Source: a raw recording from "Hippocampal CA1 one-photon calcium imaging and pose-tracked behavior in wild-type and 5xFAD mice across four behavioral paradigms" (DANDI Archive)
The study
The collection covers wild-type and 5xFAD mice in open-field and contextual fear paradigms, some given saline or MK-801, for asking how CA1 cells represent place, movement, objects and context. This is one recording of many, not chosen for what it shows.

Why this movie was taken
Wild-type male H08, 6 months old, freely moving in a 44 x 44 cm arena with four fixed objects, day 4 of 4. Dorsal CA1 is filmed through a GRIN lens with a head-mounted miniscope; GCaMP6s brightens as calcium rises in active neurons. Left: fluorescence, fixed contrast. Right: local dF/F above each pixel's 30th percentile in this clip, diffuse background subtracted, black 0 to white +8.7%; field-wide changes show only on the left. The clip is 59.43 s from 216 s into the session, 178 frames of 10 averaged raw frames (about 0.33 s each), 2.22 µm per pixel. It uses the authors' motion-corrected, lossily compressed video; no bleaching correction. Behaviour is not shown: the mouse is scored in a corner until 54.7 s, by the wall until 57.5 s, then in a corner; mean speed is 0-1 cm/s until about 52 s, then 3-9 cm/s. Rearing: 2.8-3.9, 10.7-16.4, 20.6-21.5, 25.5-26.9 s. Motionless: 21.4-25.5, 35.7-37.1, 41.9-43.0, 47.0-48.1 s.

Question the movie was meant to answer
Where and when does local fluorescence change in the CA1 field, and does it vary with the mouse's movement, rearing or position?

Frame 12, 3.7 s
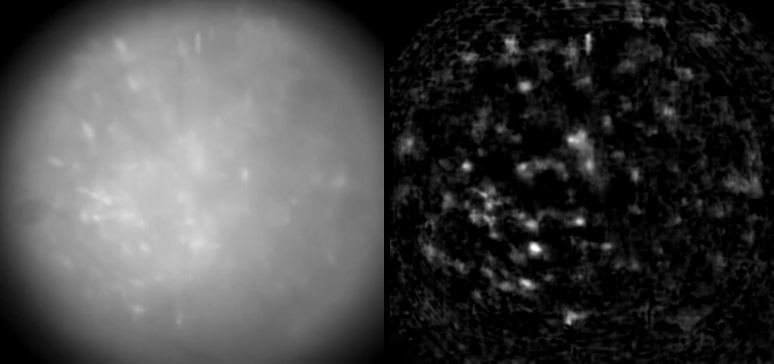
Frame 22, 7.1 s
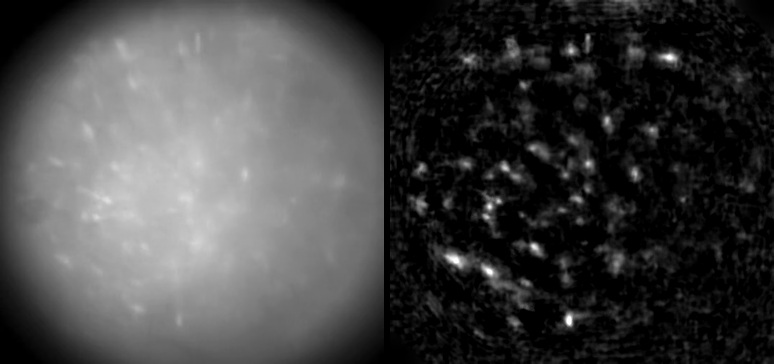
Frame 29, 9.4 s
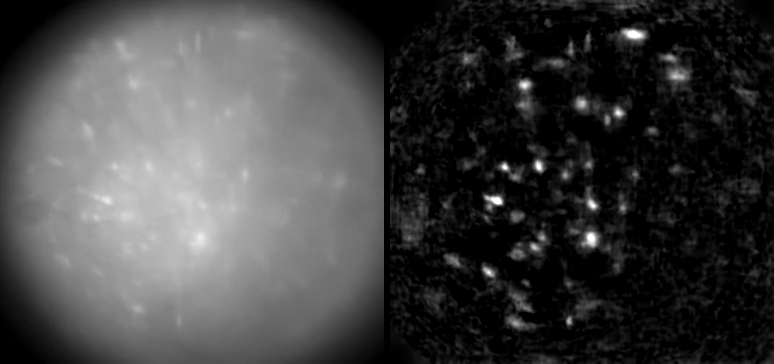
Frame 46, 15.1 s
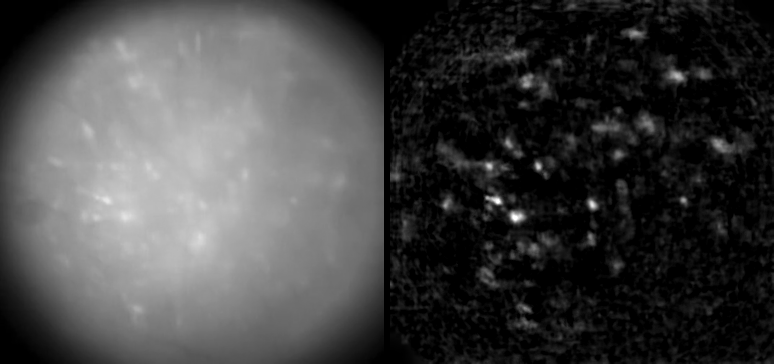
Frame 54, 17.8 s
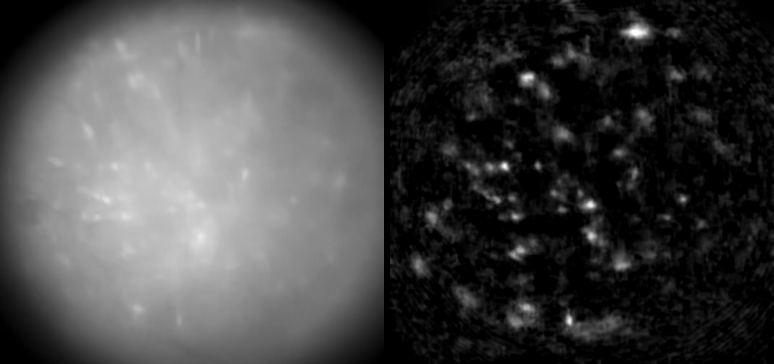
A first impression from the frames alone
One lower-edge source brightens repeatedly at one location through rest, then is not seen again after about 44 s. Seen: a source at what appears to be one fixed position brightens near 1.3 to 2.4, 7.1, 16.8 to 18, 21.8 to 23.5, 28, 33.9, 37 to 39 and 41.3 to 42.3 s, fading between many of these, and is not evident in the sampled frames after 44.3 s, including all of movement. The notes report these episodes piecemeal. Inference: a single rest-preferring or intrinsically bursting cell, possibly an interneuron, would fit. The events span rears, immobility and quiet rest, so no scored behaviour explains them. A fixed bright structure lies there in raw fluorescence, so small displacement could mimic some events.

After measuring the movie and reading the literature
One CA1 cell bursts repeatedly, then stops
A single hippocampal cell gave nine clear calcium bursts in 41 seconds while the mouse was almost still in a corner and then stopped about ten seconds before the mouse moved; the day before it gave one burst in a minute, so neither rest nor place is shown to be what drives it.

What is missing comes first. The whole-session trace, the mouse's coordinates and ripple recordings could not be examined, so why this cell fires, and what class it is, remain untested.

What is seen is solid. One compact source near the lower edge of the CA1 field brightens nine times in the first 41 s, each with a fast rise and a decay of some three seconds. The rises are in raw fluorescence, not only in the processed panel. The seven centroids measured agree within a pixel, and early and late footprints match, r=0.89. The trace does correlate modestly with image shift and sharpness, but a full-pixel displacement changes contrast by at most 0.26 grey levels, against 1.7-6.7 at onsets. Averaging ten raw frames may merge events but cannot create these.

No new rise follows the 40.6 s burst: 0.53% at most, against 2.6-9.2% for events. The field brightens and blurs late, and a bright neighbour drops to 71% of its contrast, so some of this source's fall to 25% may be optical. The silence starts about ten seconds before movement, and having none in the 7.4 s of movement has a chance of 0.22.

The reader's rest-preferring or intrinsic burster is not supported. Regularity fails (p=0.20). Only one of nine onsets falls in a scored motionless bout, where 1.3 are expected. The same cell a day earlier (footprint r=0.91) gave no transient for 54 s, including 18 s at 1 cm/s or less (P=0.025) and 36 s at 2 cm/s or less (P=0.0006); fixed structures show that it was in focus. This comparison has a limit: day 3 contains no true immobility. It then fired once, as a corner bout began.

My leading account is a location- or context-dependent CA1 cell sampled during a long stay in one corner, at about 0.45. The evidence is thin. Only two of five scored corner bouts contain onsets, and the empty ones include a 12.6 s visit on day 3. The corners may differ, but firing on day 4 also stopped well before the mouse left. Sparse untuned bursting is close behind at about 0.3. The clustering of onsets near rear ends (3 of 9, p=0.04) was noticed afterwards.

Location-dependent CA1 firing in stationary mice is already reported (PMC13400744, opened). What is left is one unmapped example in a freely moving mouse. By a fixed threshold, other mice have many sources with as many events. The record describes no single cell and no source paper was found. The observation holds for this one cell in this one clip; its cause is open, and its interest is low.

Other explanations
1. Sparse bursting with no place or state tuning (about 0.3): two clips with one firing episode each cannot exclude it.
2. Rest-preferring cell (about 0.12). For: 4 onsets in 26 s of speed-0 bins, 5 in 26 s of speed-1 bins, 0 in 8 s at 3 cm/s or more. Against: at the day-4 rate, none in the 18 s of day 3 at 1 cm/s or less before 54 s has P=0.025 (0.044 with the 0-52 s rate), and none in 36 s at 2 cm/s or less P=0.0006; only 1 of 9 onsets lies in scored motionless bouts, 1.3 expected. Limit: day 3 has no speed-0 bin and no motionless bout, so true immobility was not compared.
3. Intrinsic burster or interneuron (about 0.08). For: second-highest amplitude of 202 sources and one of two with at least 8 events. Against: regularity p=0.20; 54 s of near-silence on day 3. The CAG promoter does not set cell class.
4. Displacement, focus or processing as the cause of the events: under 0.02. Focus and field brightening contributing to the late fading: about 0.2.
5. Rear suppression or rebound: onsets near rear ends 3 of 9, p=0.04, post hoc; onsets inside rears 2 of 9, not fewer than chance.

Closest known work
Nearest opened: PMC13400744 (passages). Head-fixed mice; CA1 place cells fire more in-field than out-of-field in active immobility (0.38 vs 0.18, normalised) and quiet immobility (0.24 vs 0.18). Same: CA1 cells firing in a stationary mouse, dependent on location. Differs: head-fixed, spikes, fields measured. Left as new here: only one unmapped example in a freely moving mouse; no new principle.
PMC6428725 (passages): CA1 O/A interneuron dendrites, with spreading transients dominating in locomotion and spreading plus local ones in immobility. Differs: dendrites of identified interneurons; it does not decide this cell's class.
PMC8775446 (not opened; abstract): miniscope imaging of CA1 place cells in free exploration.
PMC12167973 (not opened; abstract): many CA1 pyramidal cells are sparsely active or silent.

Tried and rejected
Rest test, run late: day-3 silence at 1-2 cm/s counts against rest preference, but day 3 has no true immobility.
Day-3 focus control: three fixed structures were as bright or brighter in contrast during the silent 54 s as during the transient (12-15 vs 11, about 4 vs 4, 12-15 vs 10), so the silence is not defocus. Largest earlier rise was 1.2% at 35.3 s, a diffuse bump whose footprint does not match the cell (r=0.36).
Could processing make it? Right-panel events could be exaggerated by the 30th-percentile baseline, background subtraction and clipping at zero, but they are present in raw fluorescence. Averaging 10 frames to 0.33 s can merge fast events and blur rise times, not create nine. Lossy compression can add block texture but not one stable footprint seen on two days. Out-of-plane overlap in one-photon projection is possible; stable footprints make two cells unlikely, not impossible. The 59 s excerpt does limit every claim about rest, place and rate.
Automated onset detection in a check missed two of nine events. Periodicity: autocorrelation peak 50th of 205. Population shutdown: source onset rate 4.7 per source per min at 0-44 s, 4.5 at 44-52 s and 3.5 in movement, so not general; 38 of 202 sources are as quiet late, so going quiet is common.
Other movies: with an amplitude-scaled threshold, sources with at least 7 events in the strongest quartile were 2 of 51 here, 0 of 51 on day 3 and 0 of 60 in H36. With a fixed 1.5% threshold, sources with at least 8 events were 2 of 202 here, 0 of 205, 10 of 240 in H36 and 20 of 96 in H26: on that measure this cell is not exceptional, though dF/F scales differ. A check failed on a software version and was redone in a check.

